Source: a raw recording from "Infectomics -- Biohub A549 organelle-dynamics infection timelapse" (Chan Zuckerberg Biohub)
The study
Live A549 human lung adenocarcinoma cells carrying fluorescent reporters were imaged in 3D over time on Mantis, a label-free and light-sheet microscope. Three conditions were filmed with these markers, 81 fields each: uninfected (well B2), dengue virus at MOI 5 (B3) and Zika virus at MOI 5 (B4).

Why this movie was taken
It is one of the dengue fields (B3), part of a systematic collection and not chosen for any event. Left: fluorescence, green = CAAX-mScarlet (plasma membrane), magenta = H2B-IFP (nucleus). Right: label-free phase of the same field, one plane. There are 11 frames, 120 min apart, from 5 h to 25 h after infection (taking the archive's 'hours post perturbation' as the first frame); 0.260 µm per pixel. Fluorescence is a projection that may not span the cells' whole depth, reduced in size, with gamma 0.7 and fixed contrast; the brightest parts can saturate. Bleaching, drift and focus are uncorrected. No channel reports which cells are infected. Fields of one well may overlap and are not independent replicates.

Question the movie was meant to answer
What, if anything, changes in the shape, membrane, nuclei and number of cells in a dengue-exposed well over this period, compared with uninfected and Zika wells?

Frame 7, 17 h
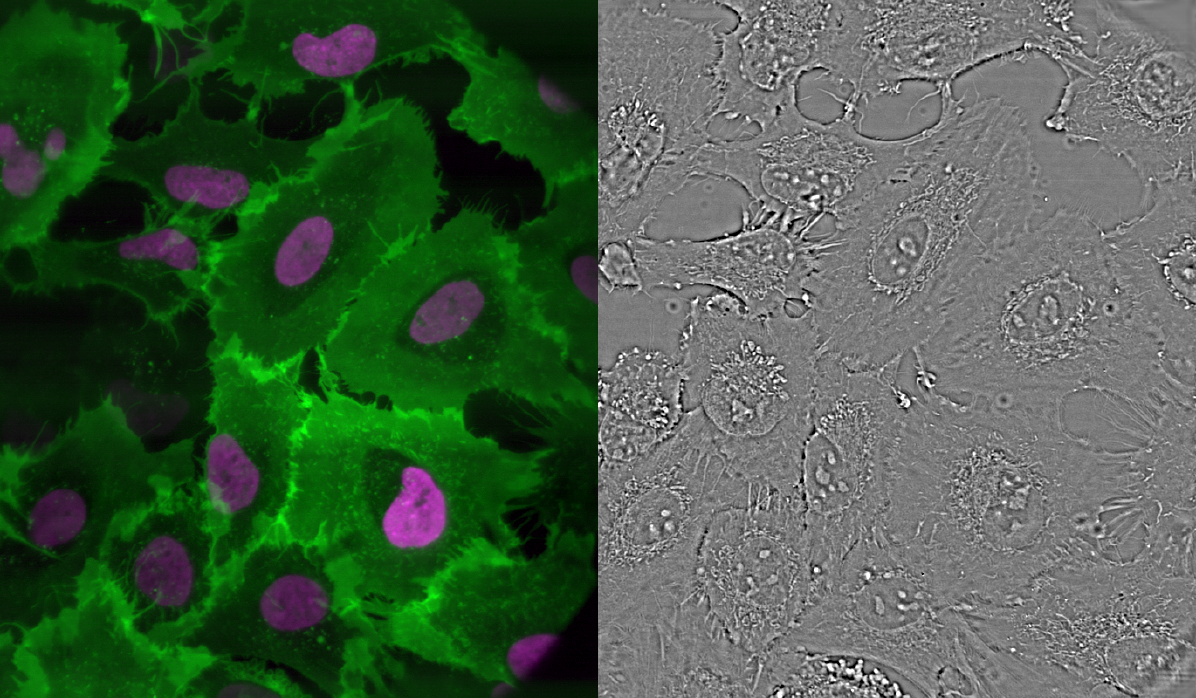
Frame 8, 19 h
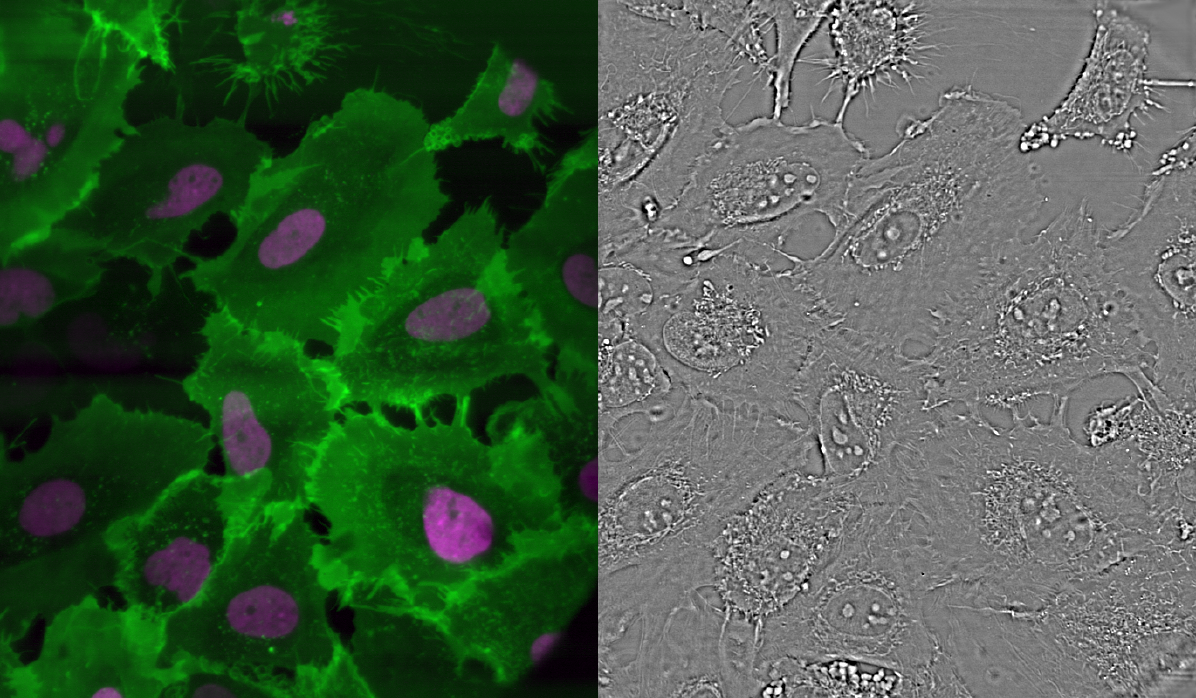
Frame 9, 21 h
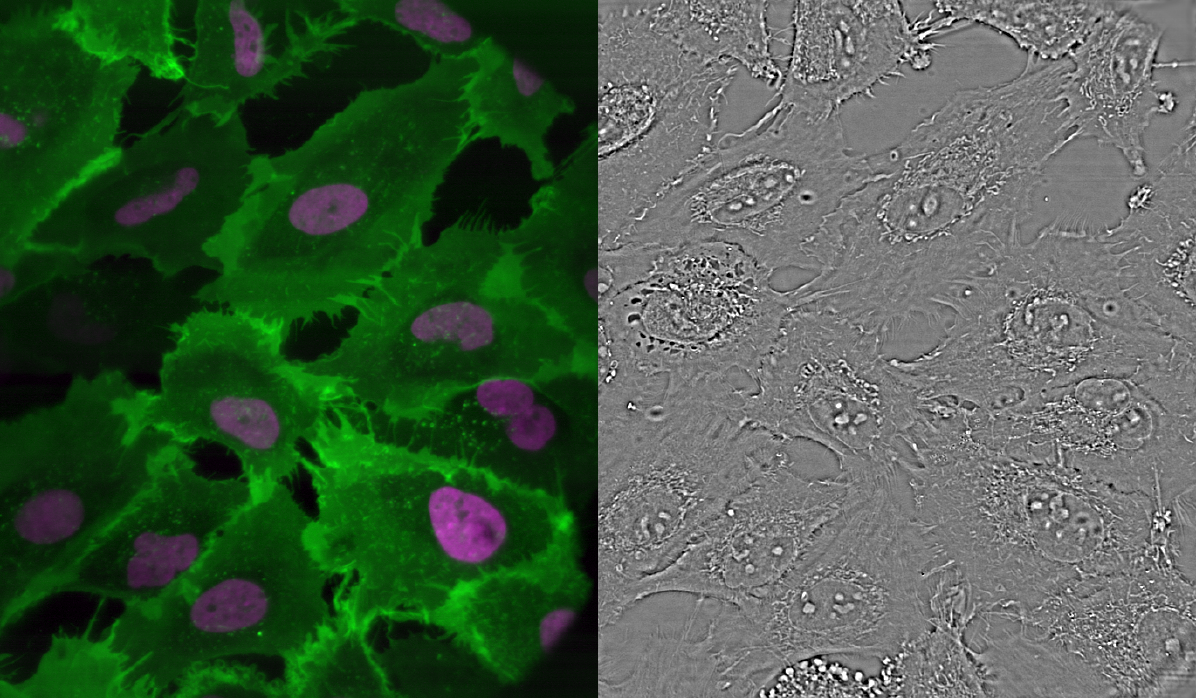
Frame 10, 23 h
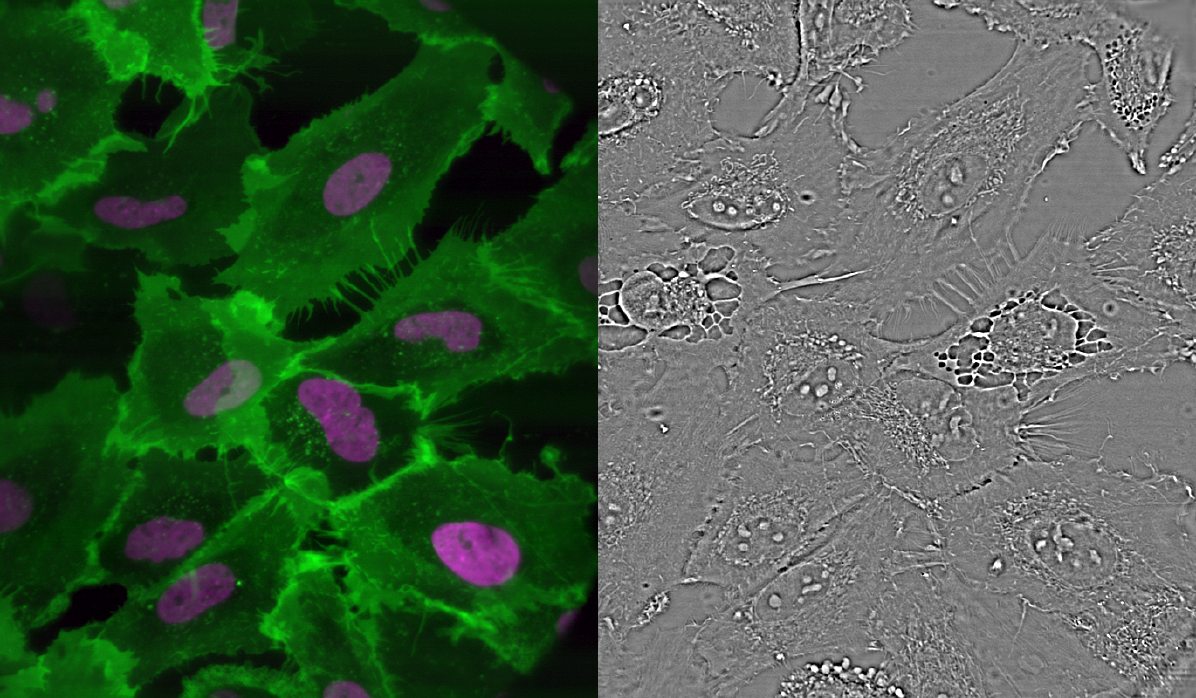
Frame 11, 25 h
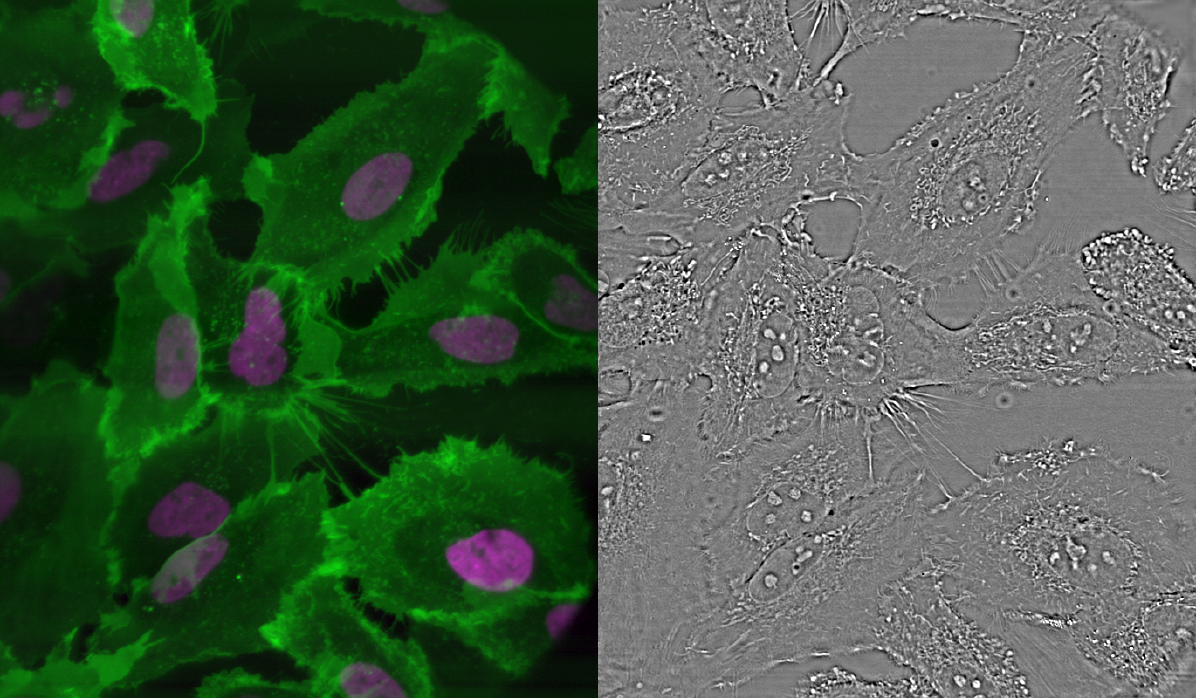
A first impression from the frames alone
Strong cytoplasmic vacuolation appears in several separated cells and largely regresses within one 2 h interval. Seen: the reporter-poor cell has small dark perinuclear bodies at 21 h. At 23 h it and the cell above the strongly labelled one are packed with large vacuoles, and the upper-right cell is foamy. At 25 h these cells are mostly granular again and still attached, and the middle cell's nucleus is uncondensed. Known: Zika can swell ER into vacuoles, but that is described as progressive and lethal. Inference: a reversible pulse would point to a recoverable ER, endolysosomal or macropinocytic swelling rather than paraptosis-like death. The notes report vacuolation in dengue and Zika fields and not in two uninfected fields, but no marker shows infection and there is one well per condition.

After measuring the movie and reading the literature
Some dengue-exposed cells vacuolate, then largely recover
In one film of a dengue-exposed culture, three cells filled with clear bubbles in a picture at 23 h and had lost most or all of them by the next picture two hours later, still attached; whether the virus caused this is untested.

What cannot be tested here comes first: only one phase plane was supplied, nothing reports infection, no marker identifies the compartment, and there is one well per condition. The cause and mechanism below are therefore inference.

In this dengue-exposed field, three cells fill with large or numerous clear compartments and then mostly lose them. At 21 h the reporter-poor cell at the left has small dark perinuclear bodies. At 23 h it and the cell above the strongly labelled one are packed with polygonal dark compartments, and an upper-right cell holds dozens of smaller ones. At 25 h all three are mostly granular: regression looks complete in the middle cell and large but less certain in the other two.

Enclosed vacuoles number 1-5 per frame up to 21 h, 17 at 23 h and 2 at 25 h, against 0-5 in 33 uninfected frames. That detector mainly scores the left and middle cells. Defocus is unlikely, since frame sharpness is nearly constant and the middle cell's organelles are in focus at 25 h. Its H2B brightness and outline argue that it is the same cell. Its nucleus dents and rounds out again, but the dent starts before vacuoles show. The left cell's texture does not return to its earlier value, and its identity is less secure. The fluorescence projection cannot have produced vacuoles seen in phase; another phase plane could still hold some.

The full rise and fall is not repeated in the five other movies. A second dengue field shows new vacuolated cells only in its last frame, and one shrunken cell there stays vesiculated from 17 h. A Zika-field cell keeps its vacuoles from 21 to 25 h. Three uninfected fields show no comparable cell.

The first reader's regression is thus supported, and completed paraptosis-like death is unlikely for these cells up to 25 h; later death is not excluded. A virus contribution is plausible, but a local osmotic or imaging disturbance remains possible because three cells swelled in one interval, and A549 cells form vacuole-like dilations after osmotic shifts. CAAX walls are not clearly enriched, which does not settle the compartment.

No paper accompanies the record. Zika vacuoles are described as ER-derived and leading to death. The nearest opened precedent is BK polyomavirus, whose transient vacuoles are endolysosomes. A limited search of open papers found no dengue-exposed epithelial cell vacuolating and recovering within hours: a new case of a known kind. All phase planes, blind scoring of all fields, short-interval ER and LAMP1 imaging and antigen staining would decide.

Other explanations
1. Single-plane, projection or reconstruction effect (about 0.08). For: one phase plane; vacuoles could lie in another plane at 25 h. Against: frame sharpness hardly changes, neighbours look ordinary, and organelles and nucleoli of the middle cell are in focus where vacuoles had been. The fluorescence projection cannot create it, since the vacuoles are seen in phase. Two-hour sampling can hide repeated pulses.
2. Identity swap between 23 and 25 h (about 0.03 middle and upper-right, 0.15 left). Against: H2B level, CAAX shape and position; the left cell is dim and at the edge.
3. Early paraptosis-like death (about 0.12). For: known Zika vacuolation leads to death; a dengue-field cell in 007008 stays shrunken and vesiculated for 8 h; the Zika cell's vacuoles persist. Against: vacuoles mostly lost, cells attached, middle nucleus uncondensed. Death after 25 h is not excluded.
4. Osmotic, light or medium disturbance without virus (about 0.3). For: three cells in one interval; A549 cells form vacuole-like dilations after osmotic shifts. Against: most cells in the frame look unaffected (not counted), the other dengue field swells one frame later, uninfected fields show none.
5. Endolysosomal overload by released virus or debris (about 0.2, overlaps the best explanation). For: a vesiculated, dying-looking cell lies near newly vacuolated cells in 007008. Against: no such neighbour obvious in the main field; no marker.
6. Lipid droplets: disfavoured, because these bodies are dark in phase; inference from optics.

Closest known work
Nearest opened: PMC11581322 (passages), BK polyomavirus in primary kidney cells. Same: virus exposure, only a fraction of cells, transient, no gross cytopathic effect. Differs: DNA virus at MOI 100-1000, from 3 h and mainly reversed by 36 h, shown to be endolysosomes; a late wave beside lysed cells. Left as new: a rise and fall within two 2 h intervals in individual cells of a dengue-exposed epithelial culture, infection unproven.
- PMC6971992 (review, opened), PMC9555206 and PMC7508361 (opened), all citing Monel 2017 (EMBO J; original not opened): Zika makes ER-derived vacuoles. Same: look. Differs: other cell types, described as leading to paraptosis-like death; no reversal in the passages read.
- PMC5342458 (review, opened): separates transient from irreversible vacuolization; dengue and West Nile vacuoles presumably ER-derived. Differs: no reversible dengue case in the passages read.
- PMC9655878 (opened): A549 vacuole-like dilations after osmotic shifts. Same cell line; differs: imposed shock, minutes.
- PMC10803372 (abstract in search only): reversible vacuolation from PIKfyve inhibition; differs: drug.
- PMC8121593 (abstract only): dengue exposure vacuolates monocytic phagocytes; differs: blood cells.

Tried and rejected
The first detector was too loose: up to 33 hits in an uninfected frame. The stricter one misses very large, very small and edge vacuoles, so its Zika counts are not a negative. Texture SD does not separate vacuolated from rounded cells. The CAAX rim test was inconclusive. I dropped a dengue-reversible versus Zika-persistent contrast, because a cell in 007008 stays vesiculated for 8 h, and dropped the nuclear dent as proof of vacuole pressure, because it precedes visible vacuoles. H2B segmentation lost the left cell's nucleus. The remaining dengue fields were not opened because the limit of five had been used.

